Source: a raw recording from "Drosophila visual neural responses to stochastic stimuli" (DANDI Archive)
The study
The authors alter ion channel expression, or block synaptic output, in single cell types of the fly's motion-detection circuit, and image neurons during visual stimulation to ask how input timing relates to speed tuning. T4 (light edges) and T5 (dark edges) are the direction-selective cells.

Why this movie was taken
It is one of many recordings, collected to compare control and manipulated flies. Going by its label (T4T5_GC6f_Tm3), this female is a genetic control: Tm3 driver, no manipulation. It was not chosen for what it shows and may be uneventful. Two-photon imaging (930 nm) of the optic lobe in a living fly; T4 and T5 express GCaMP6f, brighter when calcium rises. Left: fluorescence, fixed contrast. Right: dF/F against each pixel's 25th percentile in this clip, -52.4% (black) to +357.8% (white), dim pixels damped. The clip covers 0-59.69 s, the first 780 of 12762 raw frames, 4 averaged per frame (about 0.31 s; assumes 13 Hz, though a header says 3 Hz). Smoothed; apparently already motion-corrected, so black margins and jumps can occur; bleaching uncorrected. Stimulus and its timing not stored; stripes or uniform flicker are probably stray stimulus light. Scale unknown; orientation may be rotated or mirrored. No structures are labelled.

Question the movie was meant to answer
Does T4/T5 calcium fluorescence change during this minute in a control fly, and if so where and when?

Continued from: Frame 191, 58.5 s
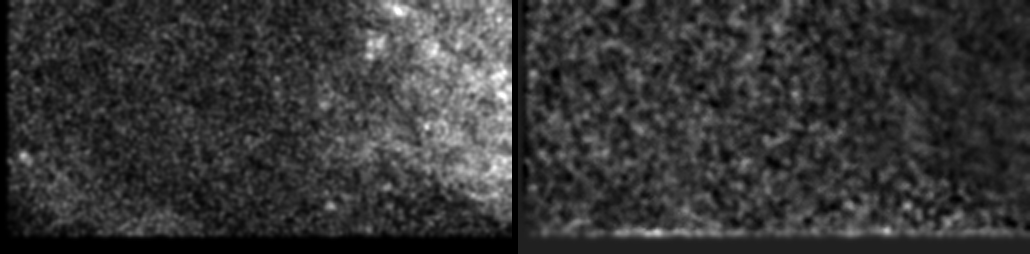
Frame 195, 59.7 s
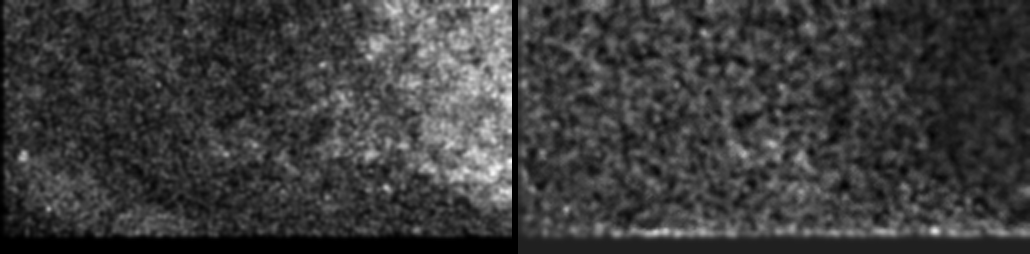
T4/T5 neurites start to respond again as the minute ends. At 59.1 s a short row of bright beads, about double local resting brightness or more, appears in the dim gap near the dense tissue. At 59.4 s one bead persists while another and faint curved streaks lie farther in, and by 59.7 s weak patches lie beyond them. This is close to where activity entered at 10.8 to 11.1 s, again with light rising, so a light edge is probably crossing in the first direction once more and T4 cells are the likely responders. The clip ends before the activity can follow the rest of that path.

The dense tissue gains about the same absolute light as the rest and shows no shared calcium rise.

Across the clip, responses come with each change in stimulus light, some 12 s apart: two passes one way, two in reverse, then this one. Steady bright or dark periods leave the cells quiet. That is what direction-selective cells of a working circuit should do, although the stimulus itself is inferred rather than recorded.

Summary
T4 and T5 neurons compute motion direction from inputs with different time courses. In earlier work, Tm3 helps supply fast excitation to T4, and T4/T5 axons end retinotopically in the lobula plate. Here the dim tissue beside the dense labelled mass carries the responses, and is probably lobula plate neuropil. Bright clumps and thin neurites light up in sequence across it at about 10.8-14.5 s and 23.1-26.2 s, moving away from the dense tissue, then in reverse, weakly at 32.6-35.4 s and strongly at 44.6-47.4 s; beads start again at the first end from 59.1 s. Each position rises up to about fourfold and fades within about half a second. Each pass falls on a change of background light: rising from about 9 to 15 s, 32 to 37 s and after 57.5 s, and falling from about 21 to 27 s and 44 to 49 s. This light is equal in absolute terms over dense and dim tissue, so it is stray stimulus light. Light and dark edges crossing the display in two opposite directions would explain both signals. Other flies in the experiment, including controls, show transients at similar times, whereas this brain moves no more during most passes than in quiet periods.

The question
Yes. T4/T5 fluorescence changes strongly but locally, in a travelling sequence through the dim tissue and at the border of the dense tissue, with five onsets about 12 s apart. It stays near rest at about 0-9, 15-21, 27-32, 37-44 and 49-57 s, whether the display is steadily bright or dark. The dense tissue has no shared calcium rise; its increase of about 30% at the two plateaus is the added light. One cluster inside it rose by about 40% at 44.9 s, probably local calcium. Slight movement accounts for many small spots at the border and in the far patch. The control circuit therefore appears to respond, but without the stimulus record its direction and speed tuning cannot be measured here. If the 3 Hz header is right, all times are longer by about fourfold.

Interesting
1. The weak third pass and strong fourth take the same path in the same direction, one with rising and one with falling light. T5 cells that prefer this direction may lie in the imaged plane while matching T4 cells do not. Confidence is moderate that the passes are visual responses, lower for T4 against T5. Timed light and dark edges in each direction would separate them.

2. Activity follows two parallel tracks, one beside the dense tissue and one farther away, used differently by different passes. They may be two lobula plate layers with opposite preferences. This is a guess; mapping preferred direction pixel by pixel, with a neuropil stain, would test it.

3. Long oblique neurites light up at 12.6, 23.7 and 46.8 s, with clumps active at the same moments. They are probably T4/T5 axons, and neighbouring axons firing in turn would explain their apparent sideways shift. The dense mass could be T4/T5 cell bodies, which would explain its small response. Sparse multicolour labelling and a depth stack would trace both.

